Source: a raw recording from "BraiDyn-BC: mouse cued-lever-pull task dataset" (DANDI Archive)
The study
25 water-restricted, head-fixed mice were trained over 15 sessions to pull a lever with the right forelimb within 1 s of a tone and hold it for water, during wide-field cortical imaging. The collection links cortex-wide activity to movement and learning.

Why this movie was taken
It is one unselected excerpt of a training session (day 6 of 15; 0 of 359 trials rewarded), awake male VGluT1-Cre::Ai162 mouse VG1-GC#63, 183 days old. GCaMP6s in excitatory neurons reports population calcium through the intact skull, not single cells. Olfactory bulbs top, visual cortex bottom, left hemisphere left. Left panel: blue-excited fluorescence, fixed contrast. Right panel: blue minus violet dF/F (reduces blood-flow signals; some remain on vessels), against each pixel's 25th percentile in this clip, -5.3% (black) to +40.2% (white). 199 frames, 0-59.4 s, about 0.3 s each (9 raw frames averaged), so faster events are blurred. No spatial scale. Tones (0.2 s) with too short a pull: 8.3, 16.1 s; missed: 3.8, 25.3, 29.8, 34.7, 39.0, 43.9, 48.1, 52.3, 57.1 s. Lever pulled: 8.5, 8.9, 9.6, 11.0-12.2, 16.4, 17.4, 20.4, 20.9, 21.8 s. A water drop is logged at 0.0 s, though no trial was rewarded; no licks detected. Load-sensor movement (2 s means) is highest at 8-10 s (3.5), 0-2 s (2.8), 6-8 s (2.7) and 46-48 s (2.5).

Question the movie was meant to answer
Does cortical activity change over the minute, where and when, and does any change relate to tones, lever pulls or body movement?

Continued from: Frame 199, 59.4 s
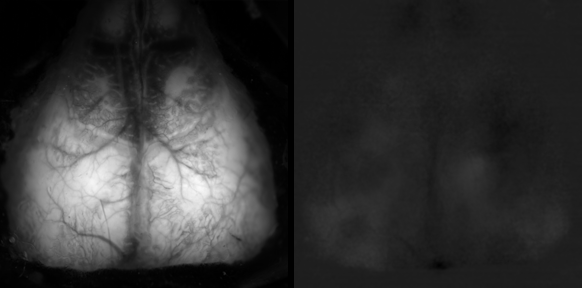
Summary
Excitatory cortical neurons report their summed spiking through GCaMP6s, and long-range, callosal and thalamic connections probably coordinate them across both hemispheres. The cortex kept switching among four states.
- Anterolateral activity, probably motor and orofacial sensory cortex, was often stronger on the right (3.3, 20.4, 23.4, 31.5, 39.9, 53.1, 55.2, 56.1 s).
- Posterolateral, probably visual, foci alternated with it (22.5-22.8, 36.6 s).
- Paired central territories, probably limb and trunk somatosensory cortex, stood out at 8.4-8.7, 17.1, 44.7 and 46.2-47.4 s.
- Fourteen sheet-wide bursts began at 6.3, 9.9, 12.3, 17.4, 21.0, 25.2, 29.4, 33.6, 36.9, 40.2, 42.0, 43.5, 51.0 and 57.3 s, 1.5-7.5 s apart. Three of them clustered within 3.3 s. Almost all rose within 0.3 s, raised the cortical mean to 14-26%, and lasted about 0.65 s at half height. A broader rise at 7.8-8.1 s grew out of frontal activity.

Frontal and central cortex often fell below reference afterwards (26.1, 37.8, 41.4, 43.2, 59.1 s), probably through suppressed firing. By 59.4 s most cortex had returned to near reference.

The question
The movie answers partly. Cortical activity clearly changes, across nearly the whole sheet and within fractions of a second. No consistent tone response appears: only two of 11 tones (25.3, 57.1 s) have a burst beginning at about the same time or just after, no more than chance predicts. Three bursts began within 0.3 s of a pull (9.9, 17.4, 21.0 s) and one at the end of the long pull (12.3 s), but this is not clearly above chance, and nine bursts came after pulling stopped. Averaged over 2 s, movement goes with olfactory-bulb signal (rank correlation 0.75) and more moderately with central (about 0.6) and overall cortical activity (0.5). After 22 s only the bulb link remains clear. In the same mouse two days later, when it pulled and licked often, broad cortical rises closely followed pulls. One minute and 2 s movement means cannot exclude small or brief responses.

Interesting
1. Recurrent sheet-wide bursts could be interictal-like events or brief arousal or facial-movement events. Their rate (0.23 per second) and size match events reported in some GCaMP6 lines, but those were usually largest anterolaterally, weak in visual cortex, and absent in a related Slc17a7-Cre;Ai95 line; that study did not include Ai162 (PMC5604087). The same mouse showed longer, pull-linked rises of similar size two days later, and another mouse of this line showed smaller brief ones at low movement. I am confident the bursts recur, but not that they are abnormal. Simultaneous electrocorticography with face and pupil video, and littermates expressing less indicator, would test this.

2. Burst weight moves between posterior (6.3, 9.9, 42.0 s) and frontal cortex (21.0, 29.4, 40.2, 43.5 s), while the central territories usually reach lower peaks. This could mean several initiation sites, or one deep trigger with variable recruitment. Anterolateral activity preceded several bursts but not all. The shift is clear; its origin is not. Analysing the raw frames for onset order, then silencing candidate sites, would help.

3. The olfactory bulbs are largely out of step with cortex: they change by only about one percent on average during bursts, yet follow body movement better than any cortical area measured. Sniffing that accompanies movement could drive them, since mitral and tufted cells lock to the sniff rhythm even without odour (PMC7378796). The dissociation is fairly secure, the cause a guess. Recording respiration with a nasal thermistor, with and without nasal airflow, would test it.

